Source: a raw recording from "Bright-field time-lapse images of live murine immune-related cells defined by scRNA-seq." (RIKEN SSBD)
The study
The depositors filmed single live mouse cells in bright field, then isolated each with an automated cell picker and profiled it by single-cell RNA sequencing, which gave its type. One set covers three cell lines (T cell, leukemia, hematopoietic progenitor); another covers primary blood CD4+ T, CD8+ T and B cells.

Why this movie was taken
It is one of many recordings pairing a cell's appearance over time with its sequencing-defined type. This cell was assigned to the hematopoietic progenitor line; the three lines were apparently imaged as a mixture (inferred from the file name). No treatment, stimulus or control is recorded; medium, temperature and substrate are unknown. Greyscale transmitted light, 20x objective, one focal plane, no fluorescent marker: brightness is optical contrast and depends on focus. 30 frames, 1 min apart, 0 to 29 min. The field is a 32 x 32 µm crop, enlarged 4x to 0.08 µm per pixel, with fixed contrast and no frames dropped or averaged. The crop appears re-centred on the cell in each frame (inferred), so travel across the dish cannot be read. Any other cell in view is of unknown type.

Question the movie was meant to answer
No specific question is stated for this recording; what do the cell's outline, surface and internal texture look like over 29 min, and do they change?

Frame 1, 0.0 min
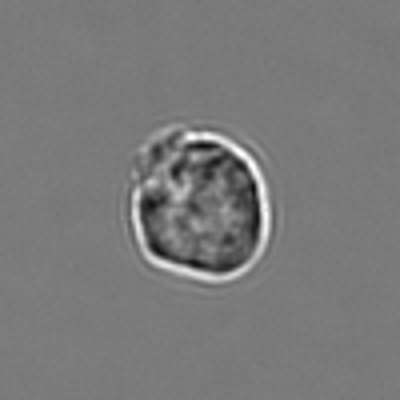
This is a single mouse hematopoietic progenitor-line cell, a type that normally grows in suspension. Such cells have a large nucleus in a thin shell of cytoplasm, and beneath the plasma membrane lies an actin-myosin cortex. Cortical tension rounds the cell up; where actin polymerises locally, or where the membrane detaches from the cortex, the surface pushes out as a ruffle, lamella or bleb. With no stimulus recorded, the movie probes only the cell's spontaneous behaviour: whether its outline, surface and interior change over half an hour before its RNA is read.

At the start the cell is intact and polarised in shape. It is about 11 by 12 µm, and most of its edge is smooth and sharply refractile, as expected of a rounded, taut body with its membrane sealed. On one shoulder that edge gives way to a thin, low-contrast, irregular cap with dark folds, probably a ruffling lamella or a cluster of small blebs; adherent debris or a piece of a neighbour is less likely but not excluded by one frame. The opposite side is slightly flattened. The mottled interior probably mixes nuclear texture with organelles and vesicles, and no nuclear boundary can be drawn with confidence. Nothing indicates division or death. If the cap is active protrusion, it should remodel within minutes.

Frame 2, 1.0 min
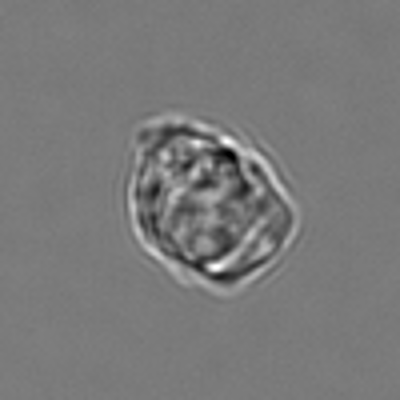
Within a minute the cell pushes thin cytoplasm out around much of its body, trading its rounded form for an angular one. Its projected area grows by roughly a fifth. This supports active protrusion over inert debris as the source of the original cap, which has become a broader, smoother margin with a corner.

On the opposite flank, a pale wedge 2 to 3 µm deep now lies outside a bright arc. The arc is probably the border of the thick, nucleus-containing body, or the old cortex left behind a new protrusion. The straight sides and corners fit actin-driven lamellae better than round, pressure-driven blebs, though a bleb that has already regained its cortex could look similar.

The weaker refractile rim suggests a thinner edge, but a focus shift or the cell rolling over could contribute to both this and the new internal texture. The larger outline need not mean greater volume, and the continuous edge gives no sign of lysis.

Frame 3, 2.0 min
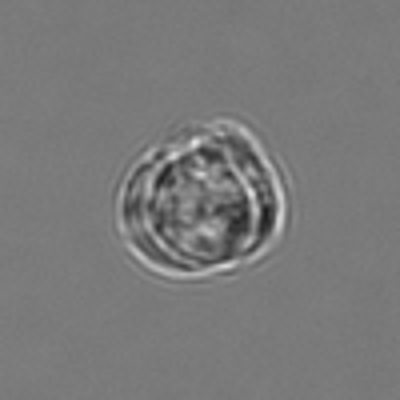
The cell has reshaped its whole margin again within a minute, drawing in its corners while keeping a wide fringe of peripheral cytoplasm. Two smooth, rounded lobes, each about 2 µm deep, now flank a body roughly 8 by 10 µm. They meet at a shallow notch where the body comes close to the outer edge, and projected area has fallen slightly, perhaps by a tenth.

The bright arcs inside both lobes probably mark the border of the thick, nucleus-rich body, though they could be cortex left behind when membrane detached. The rounded lobes weaken my earlier preference for lamellae: pressure-driven blebs, swelling where the membrane loosens and later pulled in by actomyosin, now fit at least as well. A small irregular fringe between the lobes may be a fold or a retracting protrusion.

One-minute sampling cannot show whether the earlier wedge moved around the cell or retracted as new lobes formed, and rolling could contribute. The closed outline and retained internal texture argue against lysis.

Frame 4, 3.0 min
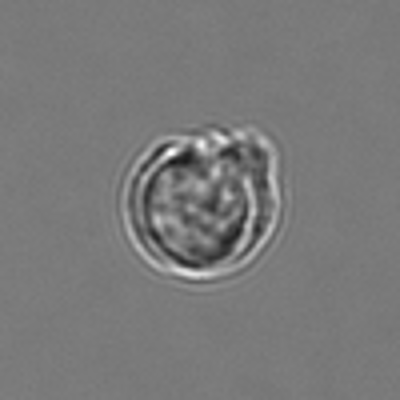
The cell draws in its two lobes and rounds up along most of its edge, while surface activity concentrates on one side. One lobe thins from about 2 to just over 1 µm and the other shrinks less. The notch between them smooths out, but projected area falls only slightly, because the folds on the active side make up for part of what the lobes lose. Cortical actomyosin contraction could explain the retraction, as it would for either blebs or collapsing lamellae.

On the side opposite the lost notch, the small fringe has become a row of bright, knobbly folds ending in a blunt corner. The folds are probably ruffles or crumpled membrane gathered as the lobes withdrew, and they resemble the cap seen at the start.

The inner arcs now trace a rounder body about 9 µm wide, open only toward the folds, where granular cytoplasm meets it. Because this border persists as the outer edge moves, it is more likely the edge of the thick body, perhaps the nucleus, than abandoned cortex, which in other blebbing cells usually disassembles quickly. Rolling or refocusing could contribute.

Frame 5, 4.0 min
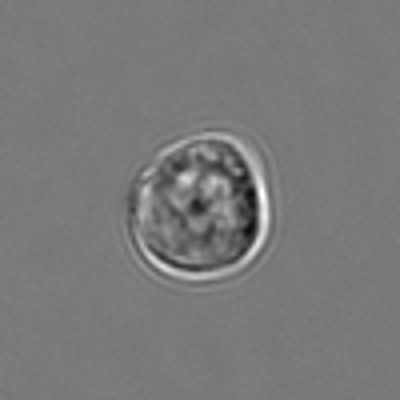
The cell has pulled nearly all of its peripheral cytoplasm back into one compact body, leaving it close to its starting size and smooth-edged form. Both lobes and the row of folds are gone, and projected area falls by roughly a seventh. A single, strongly refractile rim now follows most of the edge, as expected of a thicker, steeper margin. Cortical actomyosin tension probably drove the withdrawal, though rolling could have hidden some folds. The side that carried them is now a smooth, blunt taper.

A thin, pale crescent remains on one flank, ending at a small bright fold, probably the last of a retracting lobe or the start of a new one.

The 9 µm inner border vanished with the lobes while the body widened to about 11 µm. I therefore now favour the edge of the thick cell body over the nuclear envelope. The new dark central spot could be a nucleolus, a vesicle or a focus effect. Recovery of a smooth, closed outline argues for reversible surface activity rather than progressive death blebbing.

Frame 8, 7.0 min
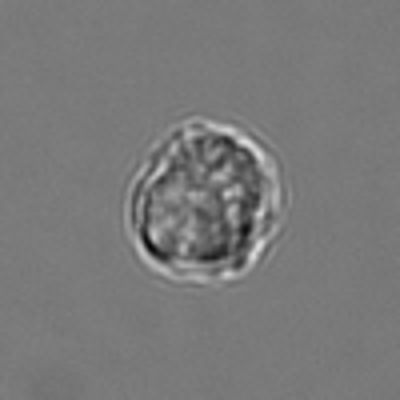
The cell soon leaves its compact state and starts another round of protrusion, which moves around its edge and ends as a thin, crumpled fringe around most of the body. The small fold seen at 4 min disappears within a minute, so it was more likely the last of a retracting lobe. In its place, two smooth, shallow crescents swell on the opposite side, as expected if pressure lifts membrane from a weakened cortex. A minute later these have partly flattened, and a fringe with breaks in its edge has opened on the first flank.

By 7 min that fringe is about 1 µm wide, the far side carries knobbly folds, one end comes to a blunt point, and projected area is roughly a seventh larger than at 4 min. The folds could be actin ruffles or membrane wrinkled as blebs were pulled in, so both mechanisms remain possible.

The dark central spot fades, so it was probably not a fixed nucleolus held in focus, though rolling or refocusing could hide it. The outline stays closed, with no sign of lysis.

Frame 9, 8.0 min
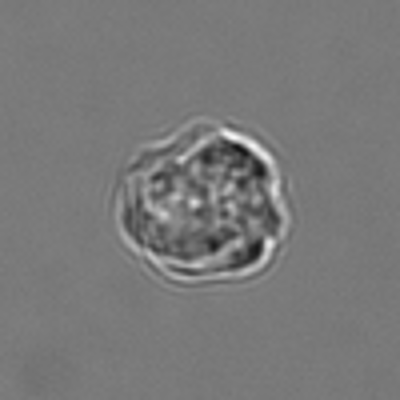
The cell gathers its thin, crumpled fringe into separate, broader protrusions while drawing its surface tight elsewhere. Projected area rises by about a tenth, so the cell is still spreading outward as peripheral cytoplasm is redistributed into fewer, deeper sites.

On the flank that carried the narrow fringe, a pale, scalloped lobe now stands about 2 µm beyond the body. Around the edge from it, where the knobbly folds were, a smooth lobe of similar depth has swollen. The bright arc at its base stops short inside the cell, so this lobe is probably continuous with the main cytoplasm, as expected if pressure drives cytoplasm through a gap in the cortex. The scalloped margin could instead be a ruffling lamella or merged blebs, so the two mechanisms may coexist.

Between them, one side has regained a single refractile rim, probably contracted cortex. Near-parallel lines on the opposite side could be membrane folds or successive cortical borders, though diffraction may contribute. The outline remains closed.

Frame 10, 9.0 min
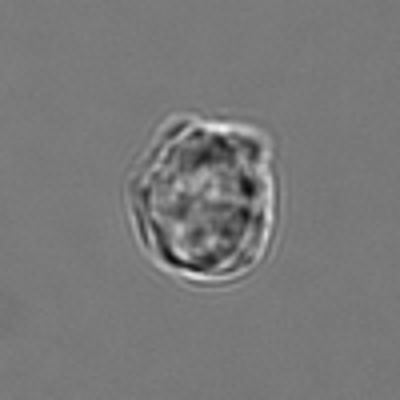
The cell pulls in both broad protrusions, narrowing from about 13 to 11 µm while staying about 13 µm long, so its projected area falls by roughly a tenth. The scalloped lobe collapses to a strip about 1 µm wide ending in a small corner, and the smooth lobe opposite thins to a similar crescent. Actomyosin contraction probably drives this second withdrawal, which is less complete than the one at 4 min.

The edge that was taut at 8 min now carries a blunt shoulder containing dark, granular cytoplasm. Pressure displaced by the shrinking lobes may have pushed it out there, although one-minute sampling cannot show a local transfer.

An inner border again outlines a rounded body through much of the circumference, with narrow pockets of cytoplasm outside it. This favours real folds over diffraction alone for the earlier parallel lines. The coarser internal texture could mean rolling or a focus change, so not all of the narrowing need be retraction. The outline remains closed.

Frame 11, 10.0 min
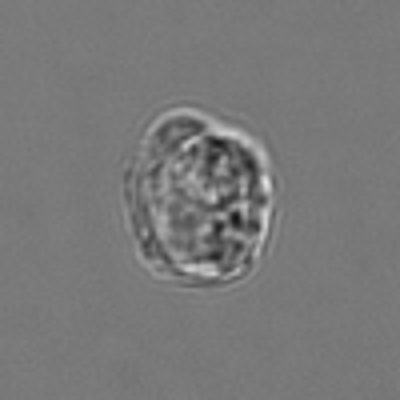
The cell refills the flank it had just been emptying: the narrow strip with a small corner swells within a minute into a smooth dome 2 to 2.5 µm deep. Its round contour and faintly textured contents fit cytoplasm driven by pressure under a loosened or weakened patch of cortex, so I favour a bleb here over an actin-driven lamella. The bright arc at its base is short and fades along the flank, suggesting that the dome opens into the neighbouring cytoplasm.

As it swells, the cell draws in the blunt shoulder beside it and restores a smooth, refractile edge there. Cortical contraction at the shoulder may have helped push fluid into the dome, but no transfer can be seen directly. Farther along the flank, the peripheral cytoplasm has broadened into a granular, layered fringe, and projected area rises only slightly.

Dark granules, probably vesicles or organelles, now lie in a different arrangement toward the opposite side, so internal flow, rolling or refocusing may contribute. The outline remains closed.

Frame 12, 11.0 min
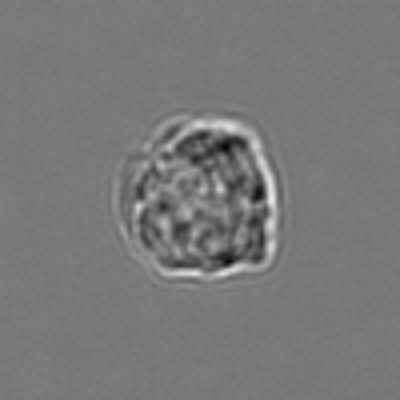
The cell draws most of the new dome back within a minute, leaving a crescent about 1 µm deep where it stood 2 to 2.5 µm. This quick swelling and withdrawal fits a bleb regaining its cortex and being pulled in by actomyosin, though a collapsing ruffle could look similar.

Along the adjoining flank, the granular, layered fringe gives way to a smooth, pale crescent 1 to 1.5 µm deep, separated from the shrunken dome by a notch. Its sparse contents suggest thin or organelle-poor cytoplasm, probably a fresh lobe or a flattened remnant of the fringe. The textured body has broadened toward it to about 11 µm, apparently taking in granular cytoplasm, which again suggests that the inner border marks the thick body rather than the nucleus.

The opposite side now has a strong, continuous refractile rim and a squared corner, so the cortex there is probably unevenly taut. Projected area changes little. The granules are completely rearranged, so rolling or refocusing may contribute; the outline remains closed.

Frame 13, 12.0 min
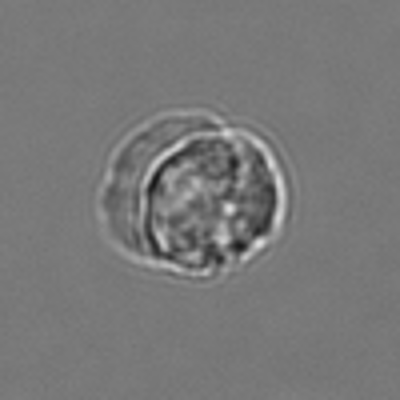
The cell now puts its protrusive activity into one flank, where the two shallow crescents give way to a single broad lobe about 3.5 µm deep at its widest, the deepest so far. A slight kink in its outer edge may mark the former notch, so two blebs probably expanded and merged, although a new lamella could have spread across both sites. Projected area rises by roughly a tenth.

On the opposite side, the squared corner disappears and the dense body becomes nearly round, about 11 µm across. Cortical contraction there probably helped drive fluid into a weakened flank. The lobe's pale, sparse contents suggest that large organelles stay behind its sharp, almost continuous base. That border fits the edge of the thick body, but retained cortex could also hold organelles back; faint parallel lines outside it may be folds or diffraction.

The refractile rim breaks beside dark granules at one point, probably at a fold or focus change, with no visible leakage.

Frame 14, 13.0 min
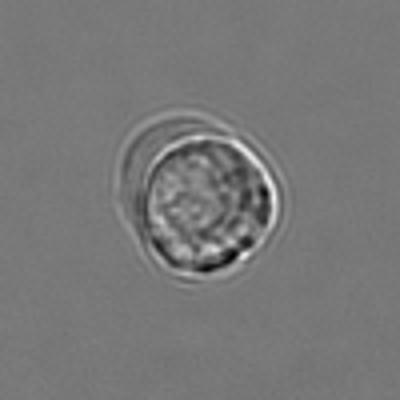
The cell begins to withdraw its large lobe but does not abolish it. It pulls in the end nearest the former kink to a narrow tapering margin, and leaves a smooth, pale dome up to about 3 µm deep on the adjoining flank. Projected area falls by roughly a tenth or more. Cortex reassembling under part of the membrane, with actomyosin contracting it, would explain this uneven retraction. The round contour and nearly featureless contents favour a pressure-filled bleb over a ruffling lamella. The lines inside the lobe have largely gone, so they were probably folds or a focus effect rather than lasting layers of cortex.

The dense body stays nearly round, 10 to 11 µm across, and its base border persists as the lobe shrinks. Dark granules now line the side opposite the dome, around a paler, finer-textured region that could be the nucleus, though rolling or refocusing could produce this arrangement. The rim gap has closed beside a small bright fold, arguing against a membrane breach.

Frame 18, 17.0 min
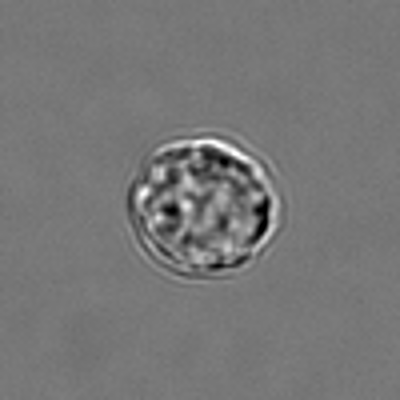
The cell draws in one bleb, inflates a second on the same flank and loses that too, ending compact but with a rougher edge. By 14 min the earlier dome is gone from a nearly round cell, leaving at most a faint second edge. By 15 min a rounded lobe nearly 4 µm deep stands there. At 16 min it is smaller but still almost 3 µm deep, with a very faint rim, and at 17 min it is gone. Repeated swelling suggests a persistently weak cortical patch, probably repaired between rounds, although rolling could have hidden the lobe at 14 min.

The second lobe's edge has less than half the contrast of the first. Its fluid probably held little protein and few organelles, or it lay above the focal plane. Because it faded more than it shrank between 15 and 16 min, its final retraction is inferred rather than followed. Such clear blisters also form in injured cells, but the intact body shows no sign of lysis.

As the lobe shrinks, the opposite side forms a corner that then softens, probably from uneven tension. The interior becomes coarsely mottled from 16 min. Organelle rearrangement is possible, but the empty background is grainier too, so a focus drift probably contributes.

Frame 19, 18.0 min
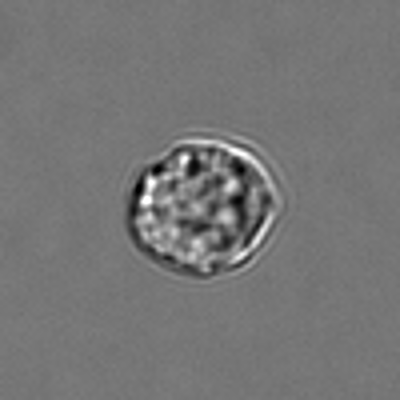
The cell shifts its peripheral cytoplasm from one flank to another without spreading, since length and projected area stay nearly the same, at about 12 µm across. The thin crescent left at 17 min merges into the granular body, which now reaches almost to the edge there. On the other side, the softened corner sharpens into a point, backed by a smoother zone up to about 2 µm deep between the granular body and the rim.

The straight edges meeting at that point are unlike the round domes of 10 to 15 min. They suggest membrane held out locally, perhaps by actin or a small attachment to the dish, rather than a freely inflating bleb; a fold seen edge-on is also possible. A shallow dent between the smooth rim and the granular flank probably marks uneven cortical tension.

The mottling persists in a new arrangement, so it was not confined to one frame. The empty background has also grown grainier over several minutes, so a slow focus drift could make existing organelles look coarser, and rolling could rearrange them. The outline remains closed.

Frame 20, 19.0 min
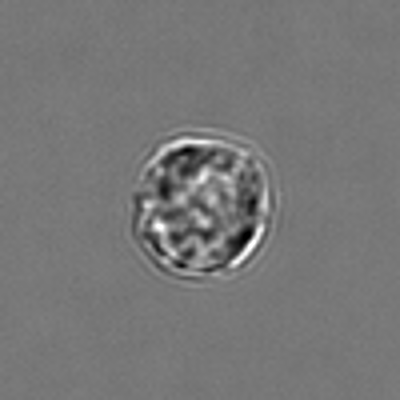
The cell withdraws its point and rounds up, shortening from about 12 to 11 µm along that axis while its other dimension barely changes. Cortical actomyosin tension probably pulled the corner in. Its loss within a minute makes a lasting attachment to the dish less likely than a brief actin-supported protrusion or fold, although a weak contact could have let go.

The smooth zone behind the point has narrowed and now holds small dark granules, so cytoplasm with organelles has probably moved back toward that edge. The dent beside the granular flank has also filled out under a continuous refractile rim, as expected if tension has become more even. Farther along that flank, however, a small step marks the end of a thin crescent outside an inner bright arc, probably a shallow new lobe or a fold.

The coarse mottling persists in yet another arrangement. The background is still grainier than at the start, so a slow focus drift remains a likely contributor and the texture alone does not show that the organelles changed. The outline remains closed.

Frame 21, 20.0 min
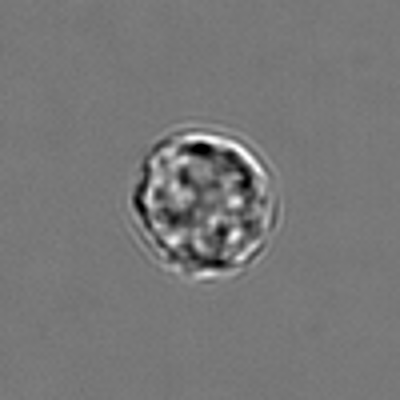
The cell stays compact, about 11 to 12 µm across, and confines its remodelling to shallow changes at the edge. No large lobe has formed since the bleb withdrew by 17 min, so cortical tension is probably holding most of the membrane close to the body, though a quiet spell of a few minutes may not last.

On the flank that carried the small step, the thin crescent has flattened into a narrow strip ending in a blunt corner, with a slightly indented edge beside it. This fits a fold or a collapsing shallow lobe pulled unevenly by actomyosin, and argues against the step being the start of a large bleb. On the opposite flank, mottled cytoplasm has replaced the remaining smooth zone, and the formerly strong rim is broken, with a faint sliver outside it, perhaps a new fold.

The interior now shows discrete light and dark spots, possibly vesicles or organelles, but rolling or refocusing could also rearrange both spots and rim. Nothing suggests lysis.

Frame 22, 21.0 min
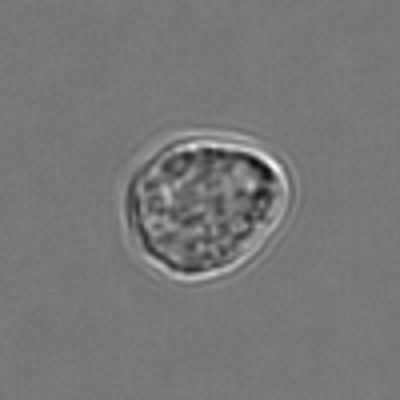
The cell leaves its compact state and extends toward one side, becoming a smooth ovoid about 13 by 11 µm with roughly a tenth more projected area. The extension is on the flank that carried the faint sliver at 20 min, which may therefore have been the start of a new protrusion rather than only a fold. A pale, organelle-poor zone 1 to 1.5 µm deep now separates the rim from a row of dark granules, and its base is less sharp than those of the earlier domes. Cortical tension has probably relaxed there, letting cytoplasm advance as a broad bulge, though a shallow bleb or lamella would look similar.

On the opposite flank the blunt corner and indentation have smoothed out, leaving a thin double edge that is probably a residual fold. The coarse light and dark spots give way to fine granularity within a minute, so the mottling was not a lasting change. The background grain falls only a little in the same minute, so rolling or a shift in the cell's own height probably adds to any focus drift. The closed, smooth rim argues against lysis.

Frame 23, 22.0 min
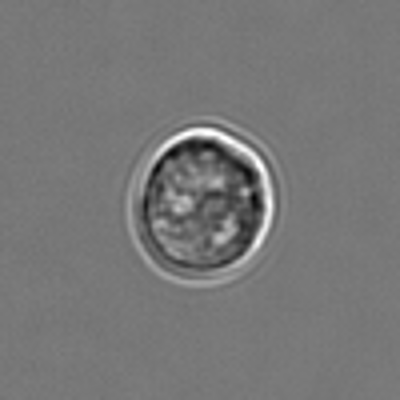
The cell pulls in the broad bulge it made at 21 min and rounds its dense body to about 10 by 11 µm. A thick, refractile rim replaces the pale, organelle-poor zone, as expected if cortical actomyosin tightened there and granular cytoplasm moved back toward the edge. Reversal within a minute suggests a brief local relaxation of the cortex rather than stable spreading, though rolling could turn the bulge out of view.

On the opposite side, a smooth, pale crescent about 1 to 1.5 µm deep now wraps much of the body. It lies partly where I saw a thin double edge and called it a residual fold; that edge may instead have been an early lobe. Fluid displaced by contraction could have filled the crescent, but a defocused halo may exaggerate it, so any change in projected area is uncertain.

One shoulder is slightly flattened over a narrow wedge, probably uneven tension. Coarse bright patches have returned inside, possibly through refocusing. The outline remains closed.

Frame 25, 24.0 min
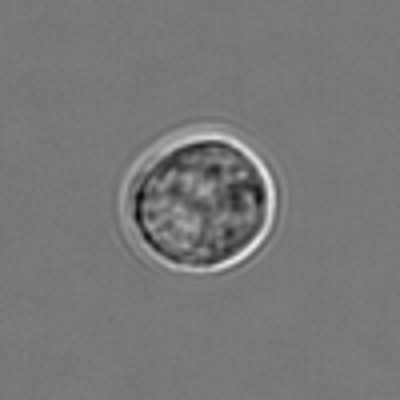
The cell moves its shallow fringe about a quarter-turn around its edge instead of enlarging it. The pale crescent empties from its original end by 23 min, where a tight, refractile rim returns, while its other end extends along the next flank and is 1 to 1.5 µm deep there at 24 min. Projected area hardly changes. Travelling blebs are known from other blebbing cells: the cortex re-forms and contracts behind while the membrane peels away ahead. Something similar probably happens here, although separate lobes could look alike at one-minute sampling.

A dark patch, probably clustered organelles, stays beside the far edge throughout, which argues against simple in-plane rotation; tilting remains possible and could also shift an optical halo.

The flattened shoulder rounds out by 23 min. Below it, a narrow pale zone opens between rim and granules but closes again by 24 min, probably another brief cortical relaxation. The dense body ends flattened beneath the fringe, about 10 µm deep there and nearly 12 µm long at right angles to it, within a closed outline.

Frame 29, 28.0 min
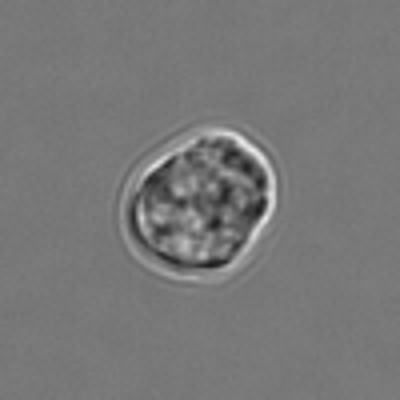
The cell returns to vigorous reshaping, so the calmer spell from 17 min was a pause rather than a lasting rest. At 25 min its shallow crescent does not continue around the edge but lies back on the flank where it stood at 22 min. At 26 min it is mainly on the neighbouring flank again, beside a folded shoulder and a corner. The cell stretches into an ovoid about 13 µm long with a blunt tip at 27 min, then withdraws the tip by 28 min, when the crescent, 1 to 1.5 µm deep, is back on the 22 min flank. This back-and-forth over one half of the edge argues against a steadily circling bleb. Neighbouring cortical sites probably loosen and contract in turn, though rocking of the cell could shift an optical halo in the same way.

Two opposite flanks are now straight or slightly indented, probably under higher actomyosin tension. Nothing marks this as a cleavage furrow.

The dark patch holds its place until 25 min, then appears as separate patches that shift or fade, so organelles may have moved or the cell tilted. The outline remains closed.

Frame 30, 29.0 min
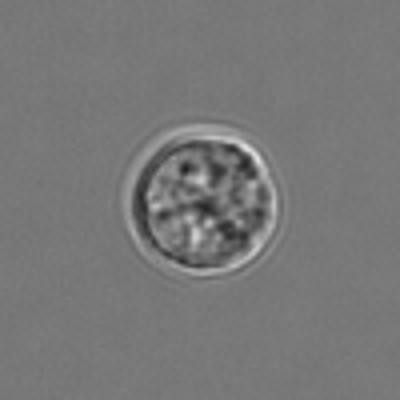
The cell ends the recording by releasing its two straight flanks and rounding into a nearly circular outline about 12 µm across, with little change in projected area. Their disappearance within a minute fits local, short-lived actomyosin tension and argues further against a cleavage furrow. The pale crescent thins along its old flank and now lies mainly over the neighbouring one, which had been straight. The cortex probably tightened at the first site and loosened at the second, by a travelling bleb or a separate shallow one, though tilting and an optical halo could shift or exaggerate this fringe.

Within the crescent, a smooth dark band up to 1 µm wide separates the rim from the granular body, probably organelle-poor cytoplasm. The dark patches have rearranged again, so organelle movement, tilting and refocusing remain inseparable.

Over 29 min the outline changed repeatedly and reversibly, with no visible division or lysis. Large domes were confined to the first 16 min; later protrusions were shallower, but activity never stopped.

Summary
This hematopoietic progenitor-line cell alternates between drawing itself taut and letting its edge push out. In other blebbing cells, membrane lifts where the actin cortex weakens and pressure fills the pocket within 10 to 30 s; cortex then re-forms and is pulled back over 1 to 2 min, probably by myosin (PMC4632591). The rounded lobes here fit that cycle, though one-minute sampling misses most of each inflation. The folded fringes could be actin ruffles or wrinkled, retracting blebs.

The cell started compact with an irregular cap (0 min), spread and formed two lobes (1 to 2 min), and withdrew them by 4 min. A crumpled fringe surrounded much of it at 7 min. Domes then came and went: a broad one about 3.5 µm deep at 12 min, and a paler one nearly 4 µm deep on the same flank at 15 min, which was fainter at 16 min and gone by 17 min. The cell stayed fairly compact until 20 min, bulged at 21 min, then carried shallow crescents that swung back and forth over one half of its edge. It ended nearly round, about 12 µm across, with one crescent remaining (29 min). It showed no division or lysis.

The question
The movie answers clearly that the outline and surface change. The cell goes from compact with a cap (0 min) to fringed (7 min), broadly lobed (12 min), compact with a broken rim and blunt corner (20 min) and nearly circular (29 min). These changes reverse, often within one to three minutes.

It answers only partly for the interior. The texture is granular or mottled throughout and coarsest at 17 to 20 min, but the empty background is also grainiest near then, so focus drift probably contributes. Dark patches rearrange, but organelle movement, rolling and refocusing cannot be separated. No nuclear boundary is certain. Without molecular labels or perturbation, the mechanism remains inferred. Two other cells of this line also reshaped their edges, one with shallower fringes and one with a lasting knob, so one cell cannot define its type's behaviour.

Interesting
1. Protrusions recur on one side: the cap at 0 min, the domes at 12 to 16 min and the crescents from 22 min all lie broadly there. The cell may keep a weak cortical sector or a polarity axis. Confidence is low to moderate, because other flanks also protrude, the cell may roll, and a lasting tilt could widen the late crescents optically. Imaging labelled actin, myosin and membrane in 3D every few seconds would test this.

2. The 12 min lobe is pale and sharply separated from the granular body, and the 15 min lobe is paler still. The base may be the edge of the thick body, or retained cortex that holds organelles back. The separation is clear, but its cause is uncertain. Actin, nuclear and organelle labels would distinguish these; myosin inhibition would test whether contraction drives filling.

3. Large domes were seen only through 16 min, while shallow activity continued. The cell may have adapted to handling, light or culture conditions may have altered its cortex, or later domes may have lain out of focus. The shift is visible, but confidence in its meaning is low. Longer movies of many cells at several focal planes, varying light dose and settling time, would test it.

